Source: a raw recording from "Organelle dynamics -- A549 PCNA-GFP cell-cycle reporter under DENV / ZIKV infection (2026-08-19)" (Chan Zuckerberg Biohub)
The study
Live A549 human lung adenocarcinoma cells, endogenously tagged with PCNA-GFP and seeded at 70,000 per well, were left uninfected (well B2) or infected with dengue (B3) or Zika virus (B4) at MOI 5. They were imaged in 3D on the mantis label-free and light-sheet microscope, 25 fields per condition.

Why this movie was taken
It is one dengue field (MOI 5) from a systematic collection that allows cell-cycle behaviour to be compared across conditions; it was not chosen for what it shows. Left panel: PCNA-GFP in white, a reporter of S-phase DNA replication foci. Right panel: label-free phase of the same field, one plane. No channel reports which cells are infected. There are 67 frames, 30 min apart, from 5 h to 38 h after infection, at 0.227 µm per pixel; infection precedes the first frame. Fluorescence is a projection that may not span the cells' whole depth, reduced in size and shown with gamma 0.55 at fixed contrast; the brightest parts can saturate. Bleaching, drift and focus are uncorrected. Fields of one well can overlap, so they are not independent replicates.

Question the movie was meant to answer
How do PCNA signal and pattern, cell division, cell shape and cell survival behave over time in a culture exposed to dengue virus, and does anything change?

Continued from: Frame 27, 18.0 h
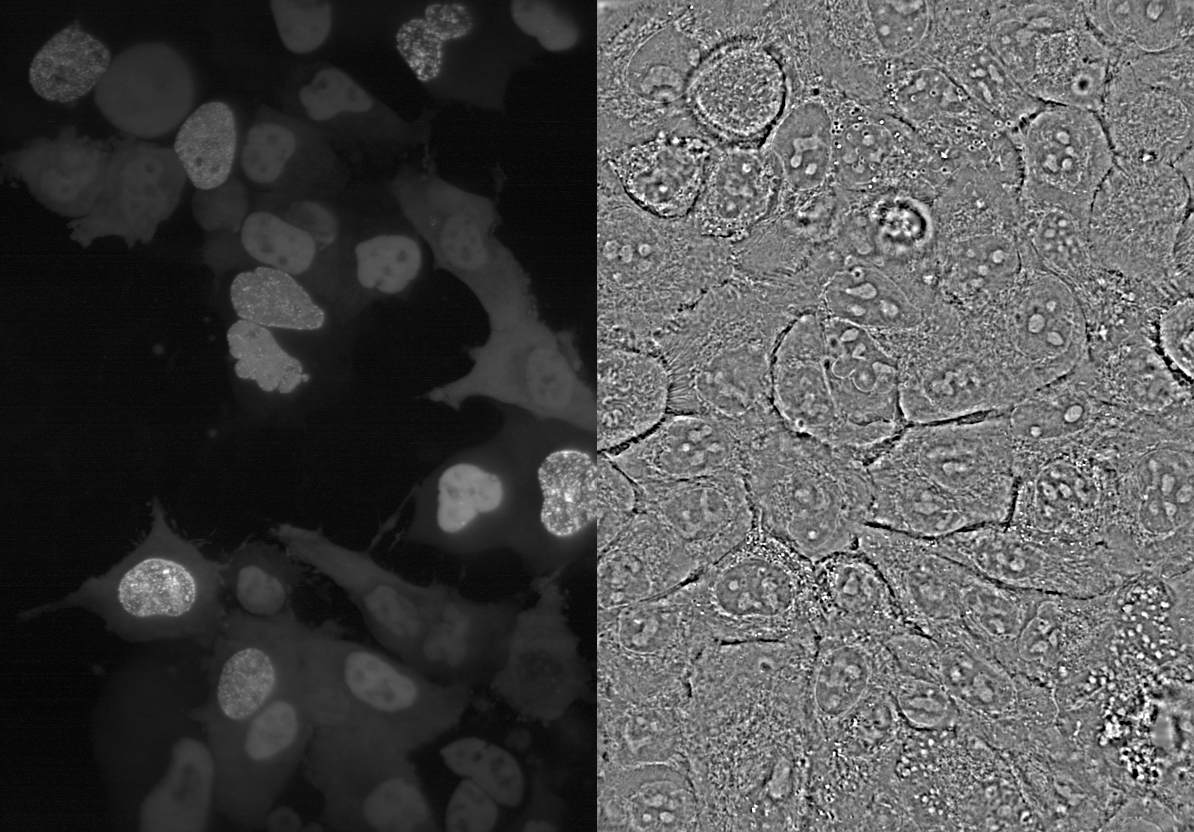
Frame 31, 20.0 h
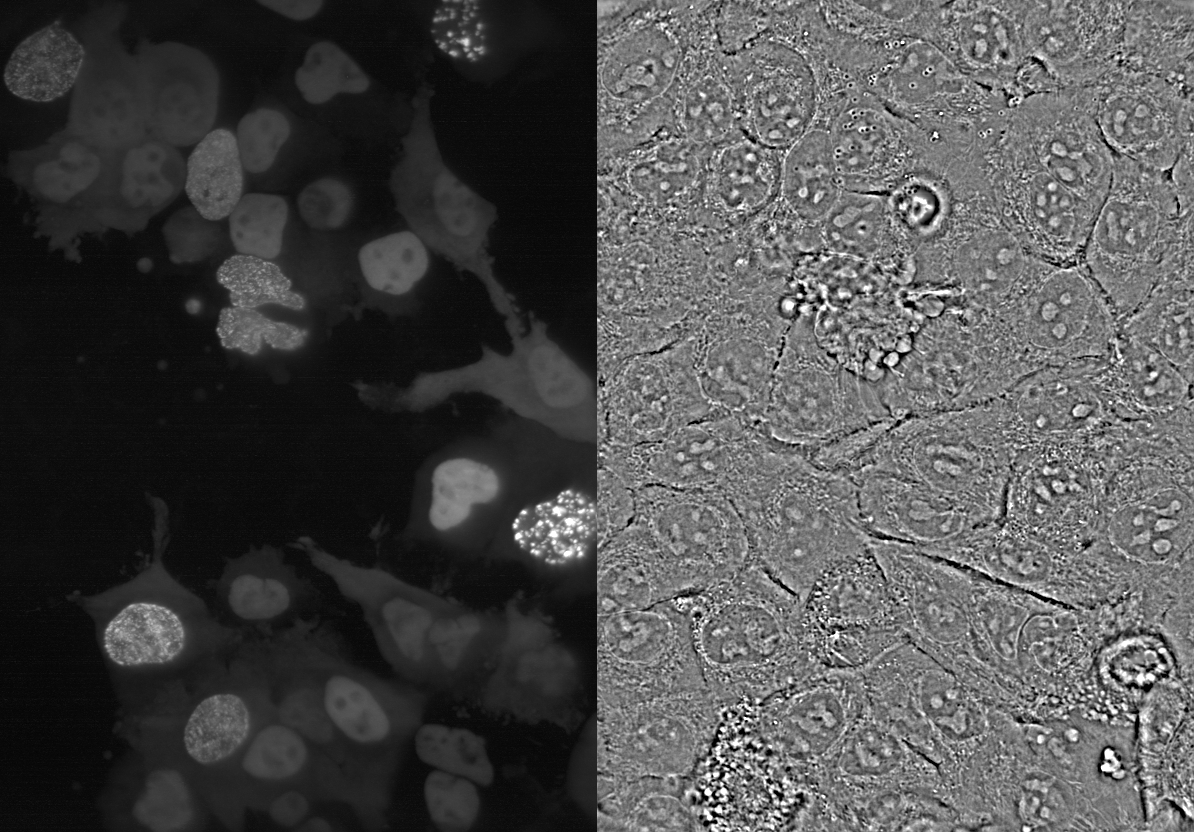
The lobed pair of nuclei, which had just finished replicating, now appears to be dying. Their PCNA stays nearly smooth, with only a few points, until 19.5 h. By 20 h both nuclei have shrunk and crumpled, PCNA is granular again, and the cytoplasm around them has collapsed into blebs and vesicles. Foci returning alongside such shrinkage probably reflect condensing chromatin rather than new replication. The simultaneous collapse strengthens the case for one binucleate cell, whose abnormal ploidy could itself be lethal.

A second granular mass forms at the lower edge by 19 h and persists, suggesting degeneration of a low-reporter cell, while the lower-right vesicle patch condenses into a few remnants. Deaths are thus accumulating, but dengue cannot be separated from ordinary loss in this field.

Cycling continues. The rounded upper-left cell divides by 18.5 h, and its daughters have flat, PCNA-containing nuclei by 20 h. The right-edge and top nuclei gather PCNA into fewer, larger clusters, marking late S phase.

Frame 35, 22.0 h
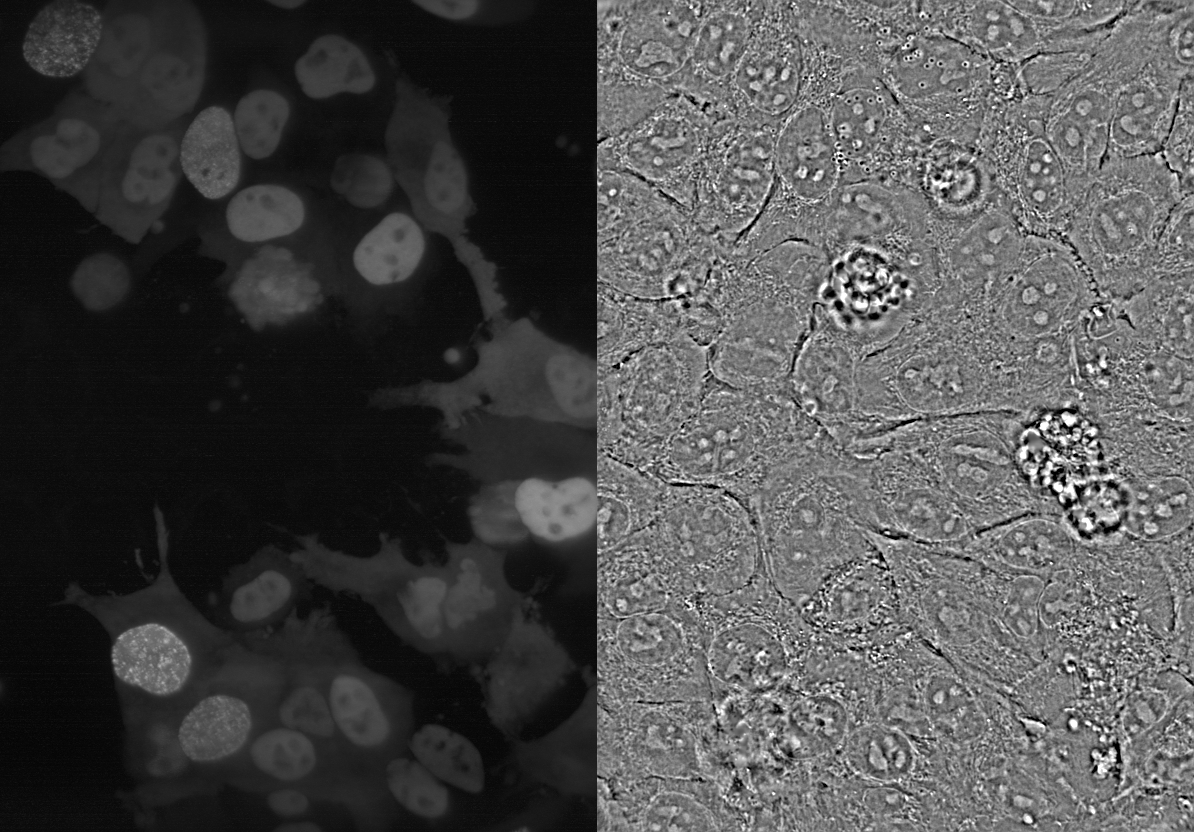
Cell death now dominates the interval, and the lobed pair's death is confirmed: both nuclei break up by 20.5 h and lose their sharp PCNA outlines, leaving a compact refractile mass with dim, diffuse signal. A second PCNA-positive cell follows. Its smooth, indented nucleus shrinks at 20.5 h as its cytoplasm turns vesicular, breaks into bright bodies by 21–21.5 h, and is only a dim smear by 22 h. Such quick condensation and fragmentation suggests apoptosis, probably with later membrane leakage. A further refractile mass appears beside it at 21.5 h with little PCNA, probably a low-reporter cell.

Neighbours survive and seem to spread into the vacated space: a right-hand cell extends a fringed margin there by 22 h. The adjacent right-edge nucleus loses most replication clusters within 30 min and is smooth by 21.5 h, entering G2, while others keep replicating. No clear division of a labelled cell is seen. Clustered deaths near 20 h would fit dengue damage, but without an infection marker or the uninfected control this remains unproven.

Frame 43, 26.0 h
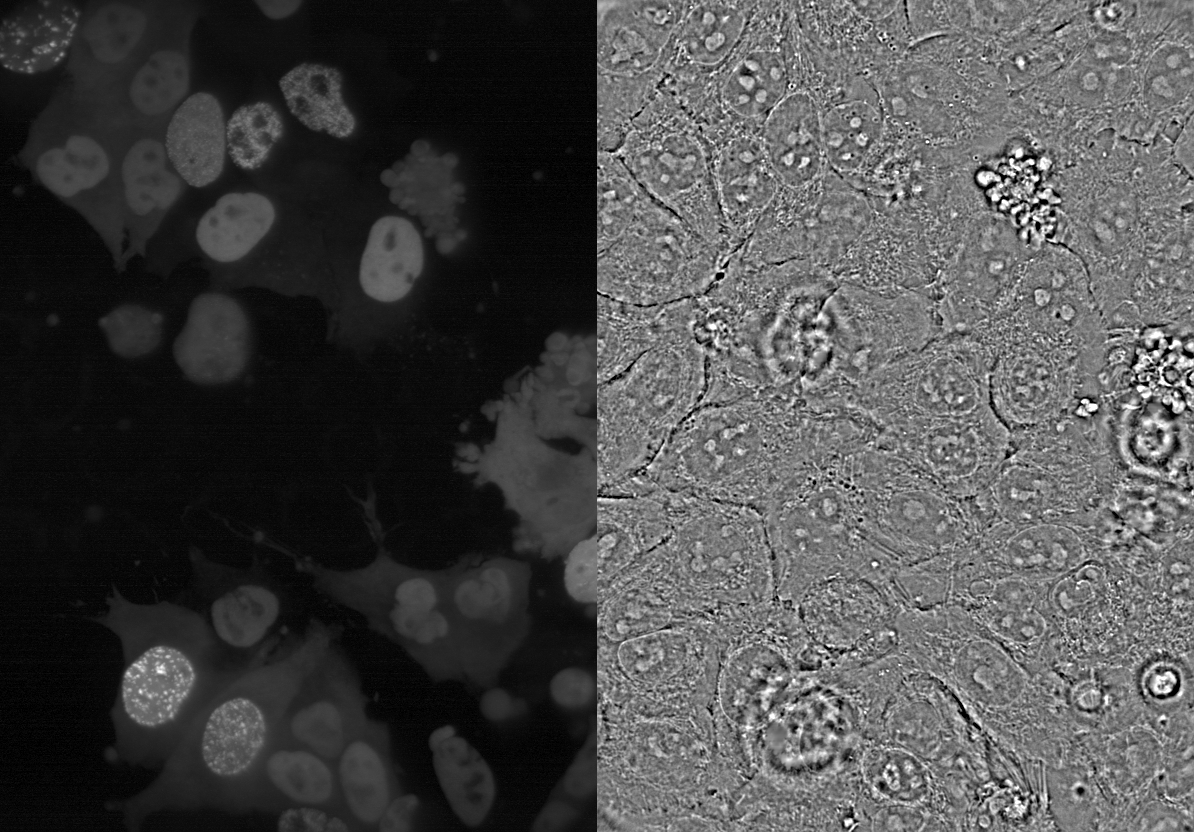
Death and division now run side by side. A spread lower-right cell breaks into blebs by 23.5 h and rounded fragments by 24.5 h. The elongated upper-right cell keeps its nucleus until 24.5 h, then is a refractile cluster by 25.5 h. Its right-edge neighbour starts blebbing and loses a clear nuclear outline at 26 h. All three carry PCNA in the cytoplasm as well as the nucleus, but so does the surviving lower paired-nucleus cell, so this pattern alone does not mark doomed cells. The lobed pair's remnant compacts, then swells smoothly by 25.5–26 h, probably as its membrane fails.

Mitosis has not stopped. The bright right-edge nucleus, smooth since about 21.5 h, gives way to a round cell full of PCNA at 23.5 h and two blebbing bodies by 24 h, a G2 of about 2 h, though no daughter nuclei are resolved. Beside it a low-reporter cell shows a metaphase plate at 23.5 h and two nuclei by 24.5 h, and another has two separated chromosome plates at 25 h.

Replication also continues: two smooth upper nuclei gain foci by about 23.5 and 25.5 h, marking S-phase entry, while the upper-left and two lower-left nuclei still carry bright foci, with larger late clusters in one of them. Rising death near one day is compatible with dengue but unproven.

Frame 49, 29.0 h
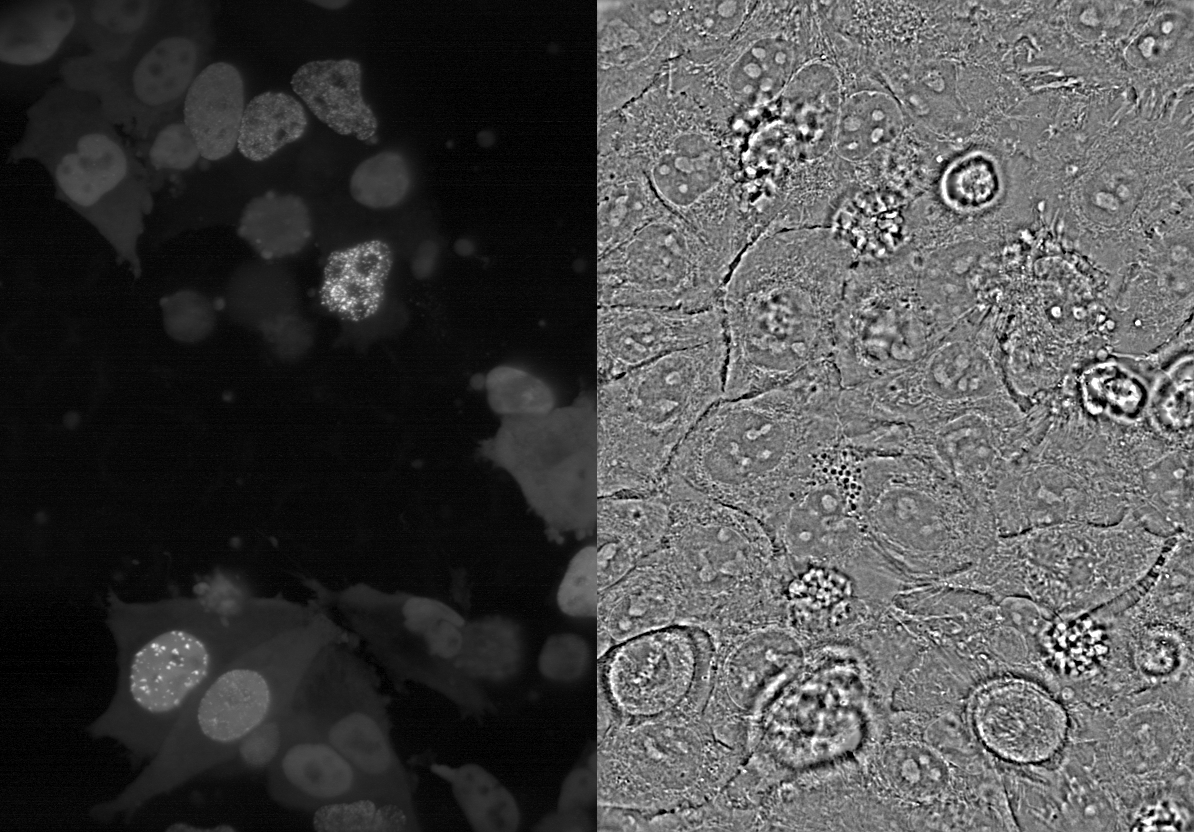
Death now takes cells with strong nuclear PCNA, so cytoplasmic PCNA is not needed for it. Of the two brightest smooth central nuclei, one turns angular at 27.5 h, breaks into bright bodies by 28 h and is a dim, rounded remnant by 29 h, an apoptosis-like sequence. Its neighbour stays smooth until 28.5 h, then carries many bright foci by 29 h around still-distinct nucleoli, more like S-phase entry than collapse. The blebbing cytoplasm beside it belongs to a low-reporter cell, whose separate nucleus phase showed at 28.5 h. In the lower paired-nucleus cell, one nucleus blurs under a refractile cluster by 28.5 h while the other persists, so these may be two cells. A nucleus above the late-S pair disintegrates by 29 h. Older remnants dim or round up smoothly, consistent with membrane failure.

Replication is slow in the lower-left pair, the daughters that gained foci at 9–10 h. About 19 h later one still holds coarse late clusters and the other has lost most foci, against about 12 h in the lobed pair. No labelled cell clearly divides, but two low-reporter cells are rounded in mitosis at 29 h, one with a chromosome plate.

The timing is compatible with dengue but not decisive: another study found little sign of death 28 h after infecting A549 cells at the same MOI (PMC3966871). Infection remains unproven.

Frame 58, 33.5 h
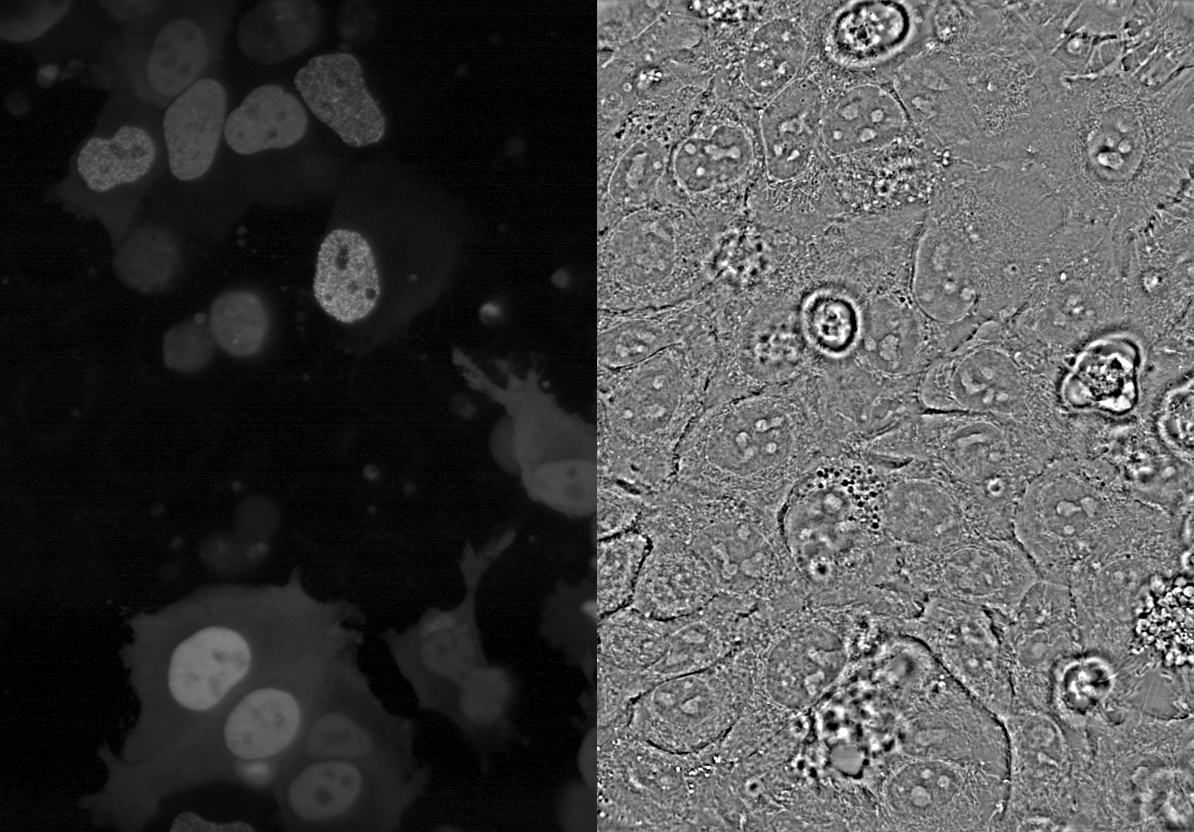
Surviving cells keep replicating and dividing while cells that died earlier lose membrane integrity. The central nucleus fills out to a smooth oval and keeps dense foci to 33.5 h, which establishes S phase, and the low-reporter cell that blebbed beside it rounds into a refractile mass. The lobed upper-left nucleus also gains foci by 30 h despite cytoplasmic PCNA, so that distribution does not prevent S-phase entry.

The lower-left pair finally finishes: one nucleus drops its last bright spots between 30 and 31 h and the other's fade by about 31–32 h, after roughly 20 h of replication. Both stay smooth, as expected in G2, even with a refractile mass apparently overlying one nucleus. An upper nucleus turns smooth by 33 h; its neighbour still replicates.

No labelled cell clearly divides, but low-reporter cells do. The two rounded at 29 h have respread by 29.5 h, when another pair of daughters is separating, and more cells round up at the left edge at 32.5–33 h.

The right-edge remnant stays a smooth PCNA-filled body until 32 h, then dims sharply by 33 h as it loses refractility, probably through membrane rupture after death; uncleared apoptotic cells are known to lose membrane integrity this way (PMC10657445). The central remnant's lobed outline becomes smooth by 30.5 h, suggesting swelling. Dengue's role remains unproven.

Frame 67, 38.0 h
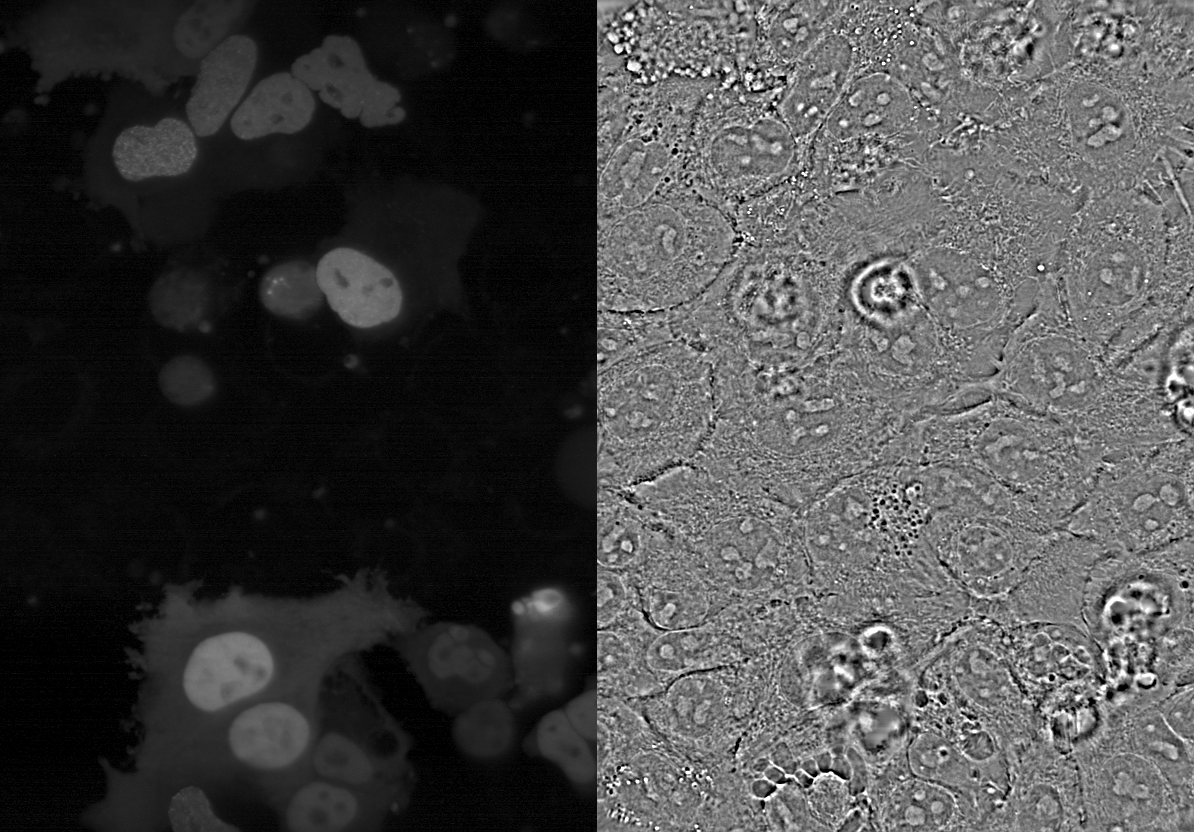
Replication still finishes in surviving cells, but some labelled cells now stall before mitosis or fail in it. The central nucleus keeps dense foci until about 35 h, is nearly smooth by 36 h and stays so, fitting passage into G2. The upper foci-filled nucleus turns smooth by 34 h while becoming lobed. In the lobed upper-left nucleus foci fade near 36 h but fine speckle is back at 38 h, so its S phase may not be over. The lower-left pair has now been smooth for 6–7 h without rounding, beyond the 1–4 h G2 seen earlier. After their roughly 20-h S phase this suggests G2 delay or arrest, from replication stress, infection, abnormal ploidy or accumulated light stress.

At the upper-left edge, a round cell full of diffuse PCNA appears at 36 h, the picture of mitotic entry. It contracts with a ragged margin by 36.5 h and respreads covered in vesicles, but shows no nuclear PCNA at 38 h, by when earlier daughters had begun rebuilding nuclei. Mitotic failure or death is likely, though the field edge cuts it off.

Deaths continue: a right-edge nucleus turns granular at 34 h and its cell breaks into bodies by 35 h. Large vacuoles appear near the lower edge, probably marking stress. Yet most of the monolayer stays attached. The pattern is compatible with dengue, but only comparison with uninfected fields could assign it.

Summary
PCNA rings DNA and clusters where it is being copied, so its pattern follows each labelled A549 cell through S phase. At 5 h the monolayer is unsynchronised: about ten nuclei replicate while others are smooth. From 5 to about 18.5 h labelled cells cycle freely. Fine foci coarsen into late clusters, clamps then leave these within about 30–60 min, and about ten labelled cells enter mitosis. G2 lasts 1–4 h. Two rounded cells present at 5 h respread and replicate by 10 h.

Death is first convincing at 14–16 h, when the apparently anucleate triangular cell blebs and loses PCNA. It becomes frequent from 20 h, when the lobed pair collapses, and continues through 35–38 h with fragmentation, vesicular masses and dimming remnants. Survivors still enter and finish S phase. After 18.5 h only two labelled cells round up with diffuse PCNA, at 23.5 and 36 h, and neither gives daughters with resolved nuclei. Low-reporter cells keep dividing, at 23.5, 25, 29–29.5 and about 33 h. Most of the monolayer stays attached.

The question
Partly. The movie clearly describes behaviour over time: replication foci form, coarsen and disappear throughout (10, 18 and 26 h), and shape in dying cells shifts from spread to blebbed, then to compact or swollen remnants (26 h), with vacuoles late (38 h). The clear change near 20 h is more death, not a block to replication or division. Labelled mitoses fall from about ten to two, but low-reporter mitoses do not (about five before 18.5 h, about eight in the longer period after). The labelled fall may partly be a cohort effect, because many labelled cells were already in S phase at 5 h and their slowly cycling daughters had little time to divide again.

It cannot say whether dengue causes the deaths, because infected cells are unmarked and light stress or crowding could contribute. Three uninfected fields of the same series show divisions continuing without an obvious build-up of refractile dead cells, while a second dengue field accumulates many from about 20 h. That favours an infection effect, but it compares single wells by eye. Few labelled cells and cells leaving the field also prevent reliable rates.

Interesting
First, the lower-left pair replicates from about 9–10 h to 31 h, far longer than the 12 h of the lobed pair, then stays smooth without rounding to 38 h. Slow replication followed by G2 delay could come from DNA damage, infection or polyploidy. I am fairly sure of both durations but not the cause; a cyclin B1 or FUCCI reporter, γH2AX and dengue antigen staining, compared with well B2, would test it.

Second, some PCNA-filled bodies seem to have no nucleus. Phase shows none inside the triangular cell, and the lower-right division at 12–12.5 h leaves two nuclei side by side and a spread fragment without one for hours. Faulty chromosome partition could make such fragments, and the triangular one dies by 16 h. I am moderately sure they are anucleate; a histone marker with a membrane marker would test it, and would also show whether the lobed pair that collapses at 20 h was one binucleate cell.

Third, some dead cells keep PCNA for hours in smooth, swelling bodies; the right-edge one dims sharply by 33 h. This suggests apoptosis followed by membrane rupture. I am moderately sure; a caspase-3 reporter with a membrane-impermeant dye would order the steps, and a caspase inhibitor would test dependence.

